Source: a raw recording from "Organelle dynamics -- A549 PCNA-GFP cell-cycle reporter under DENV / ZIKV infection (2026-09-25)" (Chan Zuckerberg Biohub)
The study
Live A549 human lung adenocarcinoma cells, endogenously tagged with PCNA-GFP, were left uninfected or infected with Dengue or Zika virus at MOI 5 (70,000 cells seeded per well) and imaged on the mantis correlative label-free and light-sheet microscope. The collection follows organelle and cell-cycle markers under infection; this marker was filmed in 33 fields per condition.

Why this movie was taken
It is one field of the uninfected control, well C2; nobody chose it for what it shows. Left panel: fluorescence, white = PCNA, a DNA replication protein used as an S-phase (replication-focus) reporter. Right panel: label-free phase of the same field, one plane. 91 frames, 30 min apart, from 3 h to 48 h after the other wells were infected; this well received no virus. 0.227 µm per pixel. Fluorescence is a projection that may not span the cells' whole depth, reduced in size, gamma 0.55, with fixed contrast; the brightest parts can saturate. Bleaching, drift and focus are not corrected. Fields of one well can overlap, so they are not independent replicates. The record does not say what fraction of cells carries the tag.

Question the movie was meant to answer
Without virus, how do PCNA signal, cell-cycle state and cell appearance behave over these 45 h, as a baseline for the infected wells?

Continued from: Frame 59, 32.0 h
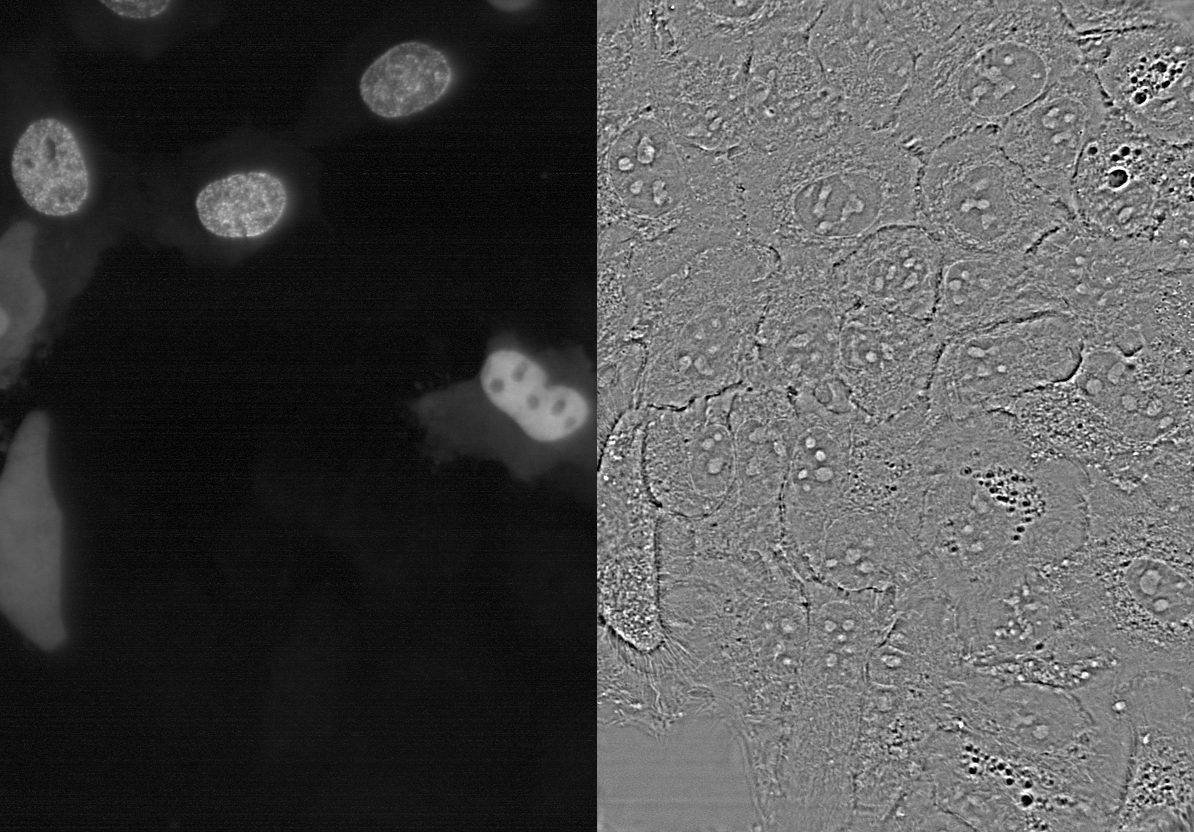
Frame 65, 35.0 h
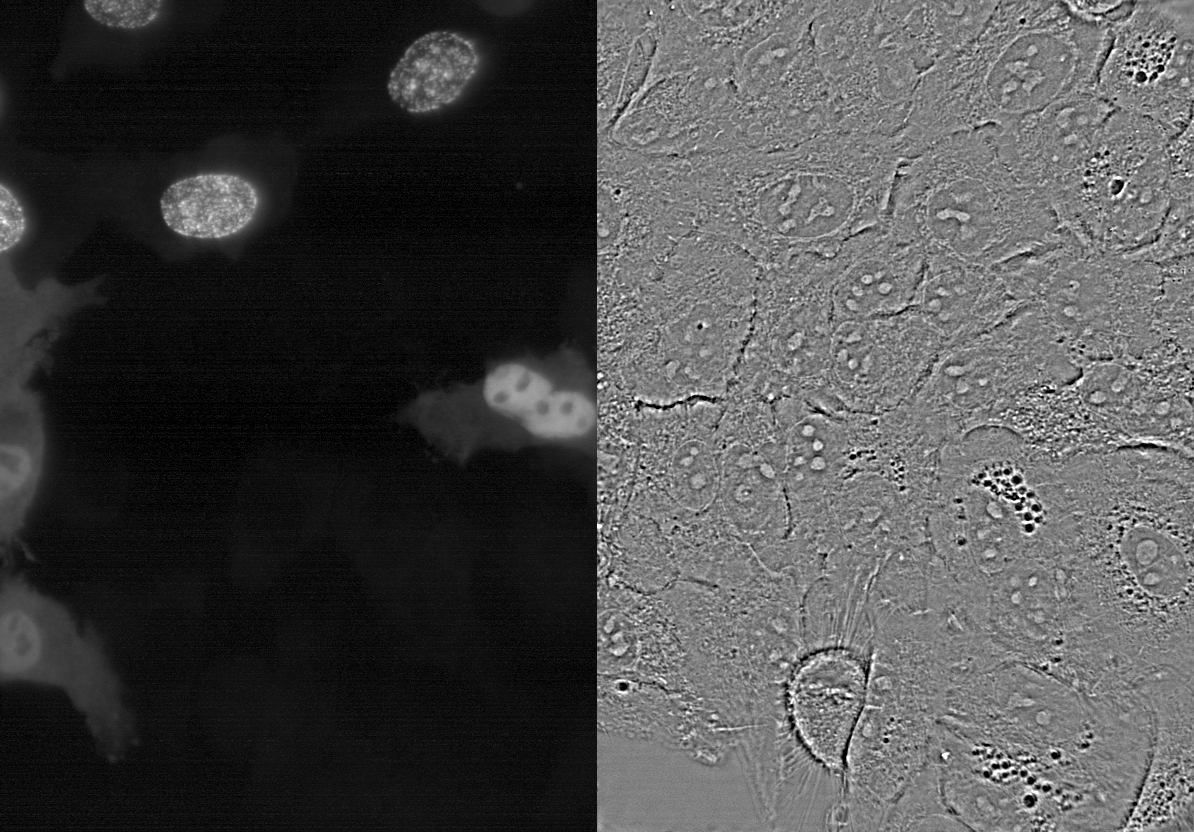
The last edge sister completed mitosis, and its daughters are in early G1 with nuclear import still incomplete. The spindle-shaped cell of 32.0 h had rounded into a lobed, PCNA-filled body by 32.5 h and become two spreading cells by 33.0 h. Their nuclei, visible from about 33.5 h, are only modestly PCNA-enriched around dark nucleoli at 35.0 h, while the cytoplasm remains bright. Import therefore probably lasts for hours, although thick, recently spread cytoplasm may mask it. The other edge sister's visible daughter is extending a protrusion into the patch.

The S-phase nuclei keep advancing: the upper one now has discrete, brighter PCNA clusters in a darker nucleoplasm, entering late S, while the middle one trails with dense patches and a beaded rim.

An untagged cell near the free edge, flat at 34.5 h, rounded by 35.0 h over retraction fibres, with a central textured bar suggesting a metaphase plate. The far nucleus remains smooth after 32 h, its two lobes now more distinct and seemingly overlapping, strengthening the case for binucleation. Its cell is slowly pulling in: the visible footprint has fallen from about 1,500 µm² at 27.5 h to about 1,000 µm², and its cytoplasm has grown thicker and more granular.

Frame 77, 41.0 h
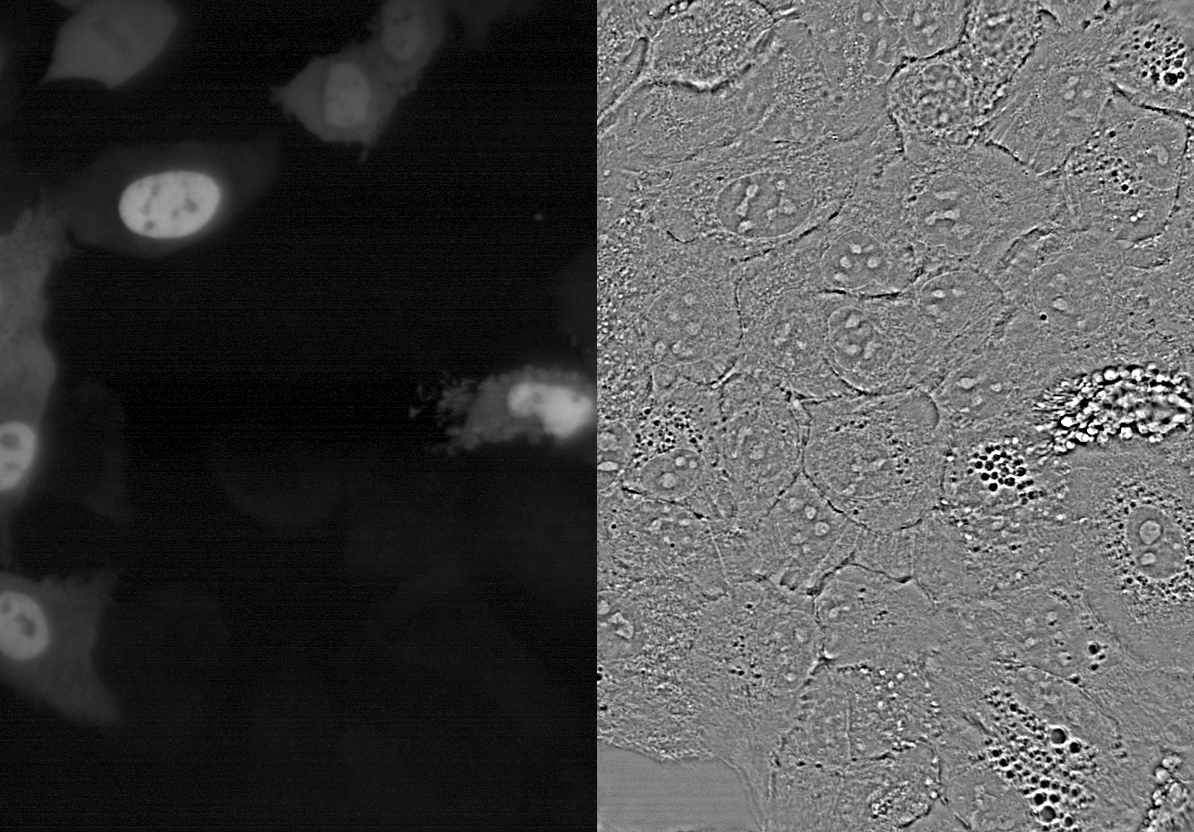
The far two-lobed cell, focus-free since 3 h, is probably dying. The slow retraction and thickening of the past 10 h or so gave way between 40.5 and 41.0 h to sudden collapse, and the cell is now a blebbed, vacuolated mass trailing fragments. PCNA stays concentrated in a condensed, merged nucleus rather than filling a rounded cell, which argues against mitosis. Apoptosis is plausible, but no death marker is present. This loss without virus matters as a baseline.

The central S-phase cells moved on. The upper nucleus released its last late-S PCNA clusters between 36.0 and 36.5 h; at 39.5 h the cell was round and filled with PCNA, with a PCNA-poor bar marking the metaphase plate, by 40.0 h it was two apposed bodies, and by 41.0 h daughter nuclei are refilling, so G2 lasted about 3 h. The uppermost cell also became nearly smooth by 37 h, and its PCNA is now cell-wide, indicating envelope breakdown. The middle nucleus condensed PCNA into bright late-S clusters by 39.0 h, then kept only a few specks by 39.5 h: G2.

Untagged cells also divided. A cell laden with droplets rounded at 38.5 h and was two lobes sharing droplets at 39.5 h, very probably daughters, and a cell low in the patch became two bodies at 38.5 h. The left-edge daughters are more PCNA-enriched yet focus-free about 8 h after division. The free-edge cell flattened by 36 h, supporting division.

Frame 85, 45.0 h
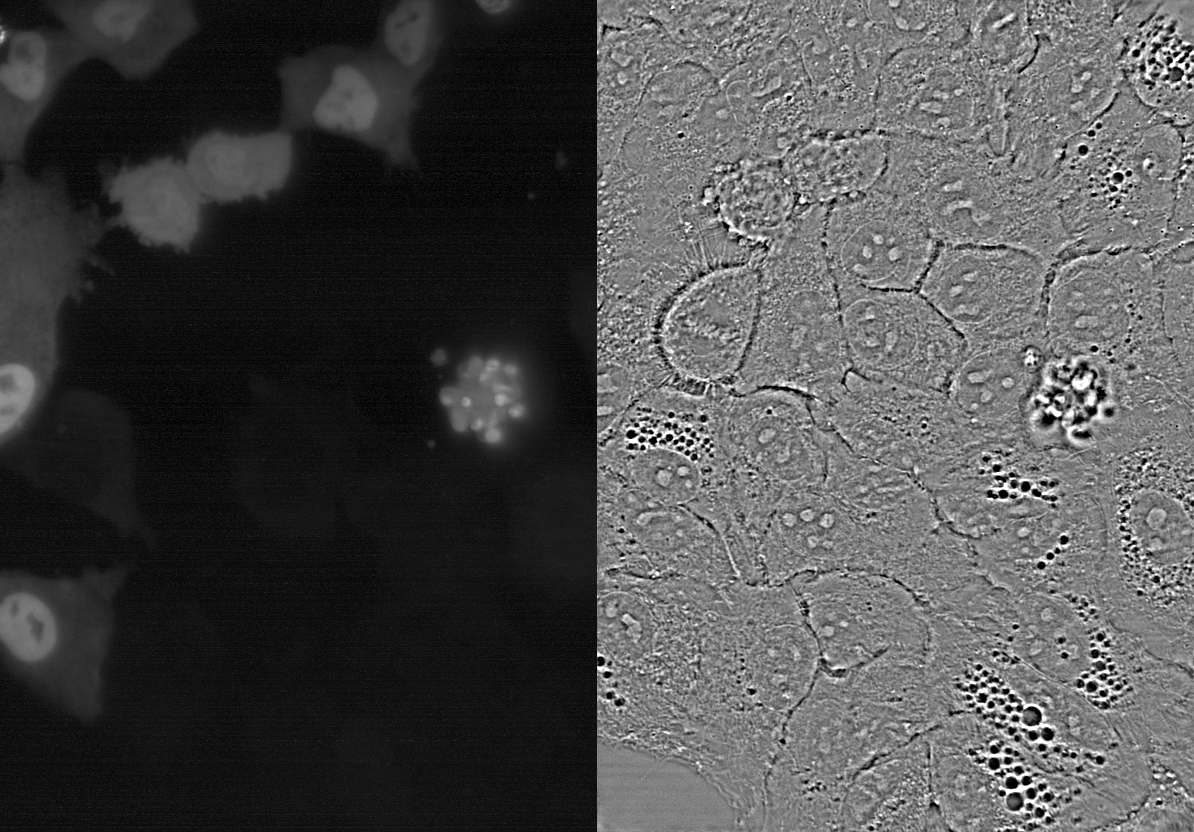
The far two-lobed cell has died and broken into membrane-bound bodies, which makes apoptosis much likelier than at 41.0 h. Its condensed nucleus gave way to several PCNA-bright pieces by 41.5 h, and it pulled away from a trail of fragments. By 42.5 h it was a compact ball of beads that had shifted position, so its adhesions had probably failed. The beads still hold PCNA at 45.0 h, which argues against early membrane rupture; no death marker confirms the pathway.

The middle cell has divided after 4 h or so of focus-free G2. Its nucleus stayed intact and smooth to 43.5 h; by 44.5 h two blebbing daughters held diffuse PCNA, and by 45.0 h they were spreading, with nuclear import barely begun. The uppermost cell also finished mitosis, forming two bodies by 41.5 h whose smooth nuclei have since refilled.

An untagged central cell, flat at 44.5 h, has contracted over retraction fibres, probably entering mitosis. The lower left-edge daughter remains focus-free about 12 h after division.

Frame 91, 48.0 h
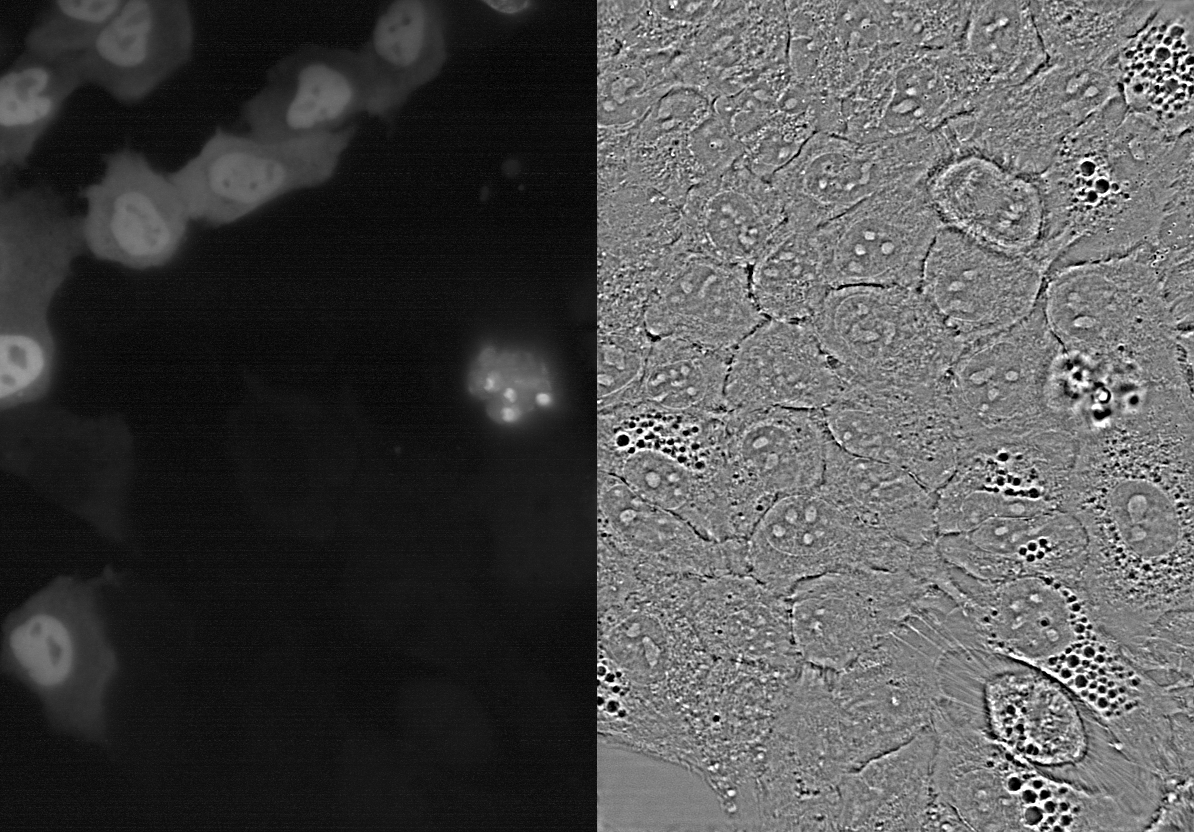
The middle cell's daughters have re-formed nuclei and entered early G1. PCNA outlined both nuclei by 45.5 h and, by 48.0 h, they are smooth with dark nucleoli, but the cytoplasm remains bright, so import or cytoplasmic thinning probably continues for hours. One daughter pushed out a ragged protrusion at 46.5 h, which was gone by 47.5 h, while it spread toward its tagged neighbour.

Untagged cells keep dividing in the now crowded sheet. The central cell contracted at 45.0 h was replaced by flat cells by 45.5 h, and others rounded at 46.5 and 47.0 h and flattened within 30 min, probably after division. At 48.0 h an upper cell and a droplet-rich lower cell are rounded over retraction fibres, likely in mitosis.

Every tagged nucleus in full view is smooth, as expected when most have recently divided. A nucleus cut by the upper border is grainy, probably in S phase, so replication has not stopped. The lower left-edge daughter has stayed focus-free for about 15 h, the longest G1 followed here, perhaps because of crowding. The dead cell's beads have loosened, but still retain PCNA.

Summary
These A549 cells spread, divide and fill an epithelial sheet, while PCNA reports the cycle of the tagged minority. PCNA is smooth in nuclei outside S phase, gathers into many fine foci, then fewer coarse clusters during replication, and fills the cell when the nuclear envelope breaks down. At 3 h three fully visible tagged nuclei were replicating. They lost their late-S clusters between about 10 and 13.5 h and entered mitosis at 13.5–16 h. A fourth, outside S at 3 h and so in G2, divided by 5 h. Its daughters entered S together at 10 h, finished at about 25 and 27 h, and reached mitosis by 29.5 and 32 h. Four other postmitotic cells entered S between about 22.5 and 27.5 h; three reached mitosis at about 39.5, 41 and 44 h and one left view in S. Untagged neighbours rounded, paired and respread throughout. One two-lobed nucleus never showed foci; its cell retracted slowly from about 28 h, then collapsed and fragmented from 41 h. By 48 h the sheet was crowded, and replication foci remained only in a nucleus cut by the border.

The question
The movie answers partly. Uninfected cells cycle asynchronously. In the five cells followed from birth to mitosis, G1 lasted about 5–7.5 h, S about 13–17 h and G2, from loss of late-S clusters to envelope breakdown, about 3–5 h; the whole took about 22.5–27 h. Three parents had G2 of 2–3 h, one further G1 lasted about 13 h and another was unfinished at 15 h. Foci show S at 3.0, 8.5 and 32.0 h; cell-wide PCNA shows mitosis at 16.0 and 32.0 h. Cells become more crowded and droplet-rich by 48.0 h, and one tagged cell dies. Rounding, blebbing and loss of nuclear PCNA are therefore not infection-specific. Few tagged cells, cells leaving view and 30 min sampling prevent population rates; smooth PCNA alone cannot separate G1, quiescence and G2. Infected wells were not seen.

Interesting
First, the two-lobed cell kept bright PCNA without foci for about 38 h, then died. It may have been binucleate or polyploid and arrested. Quiescence is less likely if these cells behave like serum-starved cells in other work, where nuclear PCNA falls (PMC5464964). The lack of foci, slow retraction and fragmentation are clear; arrest, its cause and apoptosis are inferred. DNA content, lamin, p21/p53 and cleaved caspase-3 staining would test this.

Second, the edge sisters started S together, yet finished about 2 h apart, and later G1s were longer, about 6.5–13 h or more against 5 h. Their G2 was also longer than that of the three parents. Cell-to-cell variation, crowding, or replication stress from imaging could contribute. The timings are fairly sure, the causes are not. Vary seeding density and light dose, track lineages with a FUCCI reporter, and stain γH2AX.

Third, small dark droplet-like bodies roughly tripled between 27 and 48 h, and a second control field of the same well, which may overlap, shows the same late rise. Droplet-rich cells seem able to divide. The bodies could be lipid droplets or vacuoles, reflecting density or medium exhaustion. The increase is moderately sure, their identity unknown. BODIPY and LysoTracker, with medium changes, would test this; it matters because flaviviruses are known to alter lipid droplets.

